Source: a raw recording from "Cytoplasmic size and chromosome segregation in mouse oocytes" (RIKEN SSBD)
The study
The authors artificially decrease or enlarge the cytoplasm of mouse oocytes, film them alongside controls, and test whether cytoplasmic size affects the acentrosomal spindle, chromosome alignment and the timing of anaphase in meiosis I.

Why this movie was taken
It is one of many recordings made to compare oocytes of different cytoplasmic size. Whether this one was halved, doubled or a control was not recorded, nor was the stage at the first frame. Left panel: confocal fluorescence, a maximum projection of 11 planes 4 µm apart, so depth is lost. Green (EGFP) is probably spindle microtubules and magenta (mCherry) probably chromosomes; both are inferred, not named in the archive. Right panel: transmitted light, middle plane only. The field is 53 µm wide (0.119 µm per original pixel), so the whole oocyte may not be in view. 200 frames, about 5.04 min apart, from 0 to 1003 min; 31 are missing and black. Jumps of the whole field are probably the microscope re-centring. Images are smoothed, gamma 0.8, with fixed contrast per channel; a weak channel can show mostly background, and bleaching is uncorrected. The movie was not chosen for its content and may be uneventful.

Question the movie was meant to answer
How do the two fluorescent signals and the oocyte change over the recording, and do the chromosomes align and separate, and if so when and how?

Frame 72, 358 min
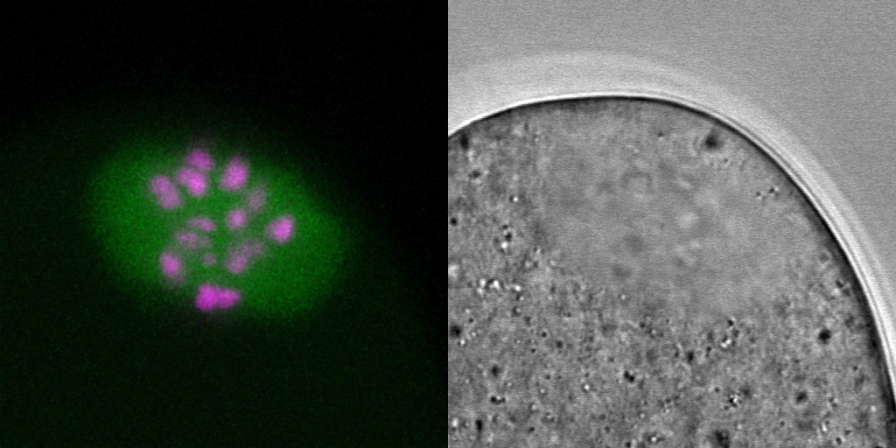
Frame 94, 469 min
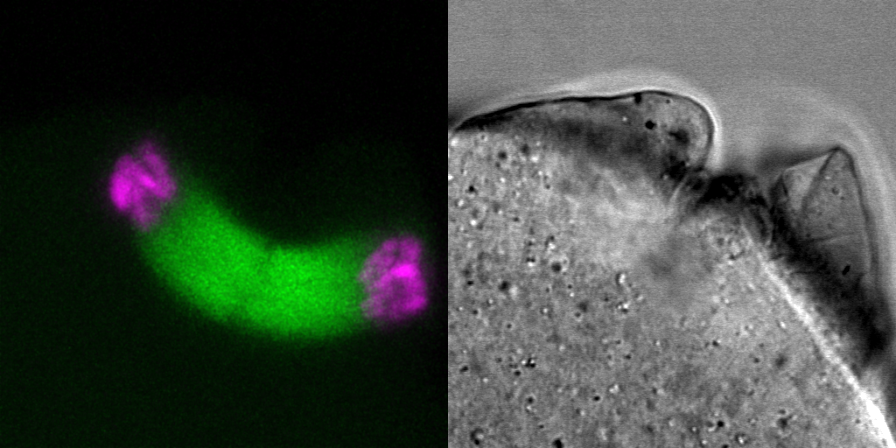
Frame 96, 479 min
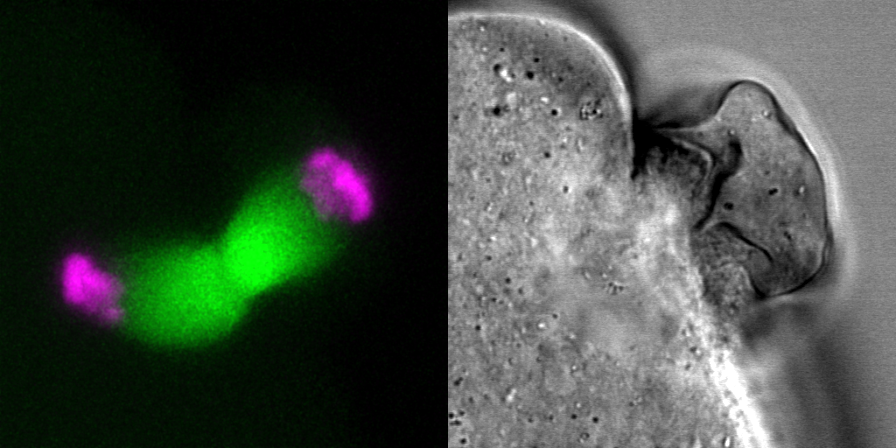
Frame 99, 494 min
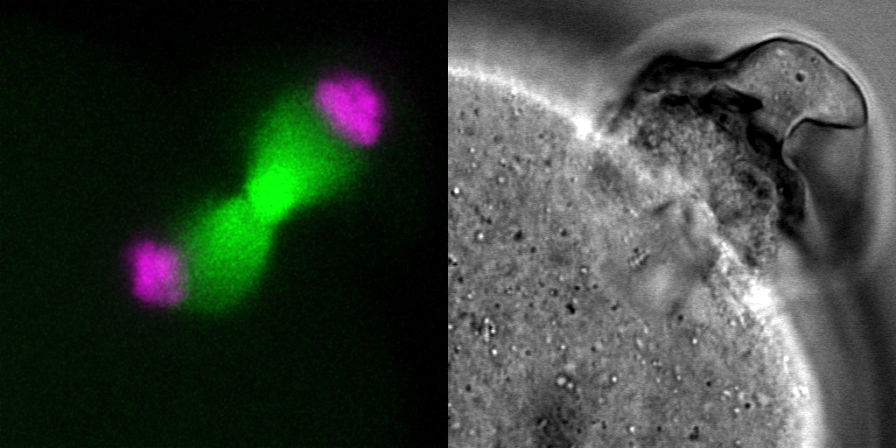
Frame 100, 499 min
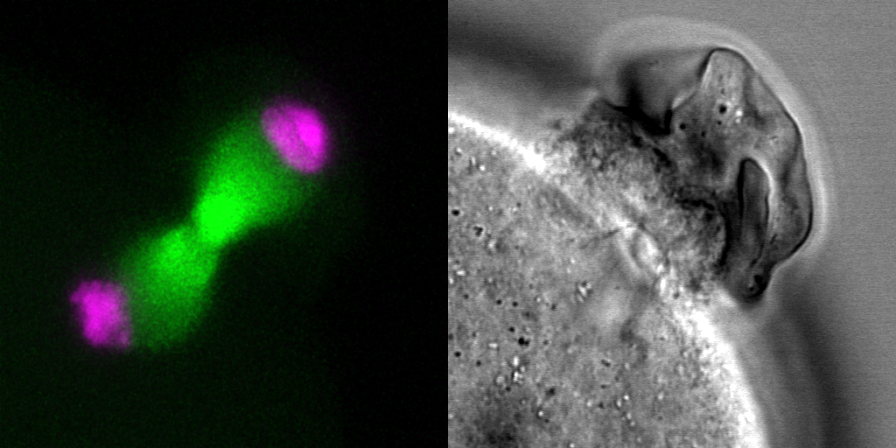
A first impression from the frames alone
The last body to align may be the one that leaves the plate before anaphase. Seen: one body stays off the belt toward the same half-spindle at 368 and 398 min. At 428 min a dimmer body still sits slightly off the plate on that side. The earlier notes report a dim body moving about 7 µm poleward by 444 min, before the sets part. Inference: these may be one unstable or univalent-like chromosome pair that joined the plate only transiently and lost two-sided attachment. The identity link and the direction match are not established in projection. If the link holds, anaphase started about 25-30 min after only apparent alignment, which would bear on checkpoint strength.

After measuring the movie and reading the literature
Late chromosome and early leaver look like different bodies
In this one mouse egg cell, the last chromosome pair to reach the middle appears to stay there until the split, while the small body that leaves first starts from elsewhere and goes toward the opposite end.

The test that would settle this, 3D tracking through the z-stacks, cannot be run: the recording is a projection and three key frames are missing. What follows concerns one oocyte, with one late aligner and one early leaver.

The first reader saw a chromosome body off the plate late in meiosis I, and a dim body leaving just before the sets part, and asked whether they were one poorly attached pair. Both sightings are real. The link is not supported.

The last aligner is a bright body on the right half-spindle. It stays about 8 µm from the plate centre in frames 74-79 and reaches the plate edge, at 3.1 µm, in frame 84 (about 419 min). A body of similar brightness stays there, 2.2-2.9 µm off the median, in frames 86, 88 and 89. The early leaver exits the left face, about 9 µm away across the plate: -3.5 µm in 88, -7.1 in 89, -14.7 in 90, ahead of its set. A single detector finds the last aligner in 82-83, nothing in 84 and 86, and the leaver on the opposite side in 88-89. In 2 of 2 frames both are visible together, with a brightness ratio of about 7 in frame 89. I put different identity at about 95%.

Several points go against a cleaner claim. The last aligner's brightness varies from 101 to 150, neighbours contaminate it, and its track has gaps. The leaver's signal varies about twofold with focus, so its size is uncertain. Projection could hide depth and could make an off-plane body look dim. It is unlikely to have produced two bodies on opposite half-spindles, but it could hide a swap during a missing frame.

What the leaver is remains inference. Most likely it is one homolog of a small bivalent released 5-10 min before the rest (about 60%). Premature separation before anaphase is possible (about 25%); the nearest paper I opened, PMC4507009, describes this with 3D tracking in aged mouse oocytes. No oscillation is seen here, but the leaver is visible in only four frames.

The timing survives: the bulk splits 25-30 min after apparent alignment. That is no evidence of a weak checkpoint, since the last bivalent was at the plate; attachment and checkpoint signals were not labelled. The final sets carry similar signal, though a one-chromosome difference could escape.

Only one of three other movies could test recurrence. L30 shows no early leaver in 4 of 4 frames, with 9 of 12 synthetic bodies recovered. The source abstract covers anaphase with misaligned chromosomes, but its full text was unavailable. What remains is ordinary late congression with slightly uneven separation.

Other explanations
Same body lost two-sided attachment (first reader): about 3%. It would have to cross roughly 11 µm of plate between 86 and 88 in an unseen frame, lose most of its signal and be replaced in place by a bivalent-bright body.
Leaver is the last aligner's own homolog: about 2%. No bridge seen, and the remaining body at 88-89 (109, 134) is not half of 82-83 (131, 117); neighbour light weakens this test.
Univalent or premature separation of a different small pair before anaphase: about 25%. For: small dim bodies near the exit point in 86 and 88. Against: no oscillation, but only four frames show it; pairing not shown.
Single chromatid or fragment: about 8%; brightness cannot separate it from half a small bivalent.
Tilted bivalent or focus artefact: under 3% for the leaver's existence, since it moves about 11 µm over 88-90; focus does affect its brightness.

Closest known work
Nearest: PMC4507009 (passages opened). 3D kinetochore tracking in mouse oocytes shows bivalents hyperstretching and separating into univalents that oscillate; errors in 20/275 aged and 0/167 young oocytes. Same: a homolog can part before the rest. Differs: 3D kinetochores and known age; here projected chromatin, one cell, no oscillation seen. What is left as new: nothing beyond one unproven case.
PMC3220673 (passages opened): one bivalent keeps the checkpoint active in half-volume oocytes. Differs: cyclin B1 read-out, no late-aligner tracking.
PMC3898714 (passages opened): says the checkpoint response to a few misaligned or achiasmate chromosomes is weak and that many bivalents undergo error correction. Differs: cohesin cleavage and Mlh1 mutants.
PMC7253481 (passages opened): Prc1 depletion increases misaligned chromosomes and delays anaphase I. Differs: perturbation.
PMC13192740 (not opened, abstract): anaphase I lagging in juvenile mouse oocytes; relevant only to the trailing body in frame 90.

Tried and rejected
A check body counts (10-21 in the plate) merge bodies and were not used as chromosome counts.
A check: leaver at 88 used a wrong coordinate, and last aligner at 88 jumped to a bright neighbour (13-px 280, 9-px 140); both discarded and remeasured.
Lower-right plate body as the leaver's partner because it dims (152, 140, 134, 97; frames 84-89): unproven, focus can explain it.
Small lower-left bodies in 84-88 as precursor or pair: contaminated by neighbours, no verdict.
L48 spread in frames 41-56 reflects a second oocyte.
Spike-in in L30 missed 3 of 12 placements, so the negative there is moderate.

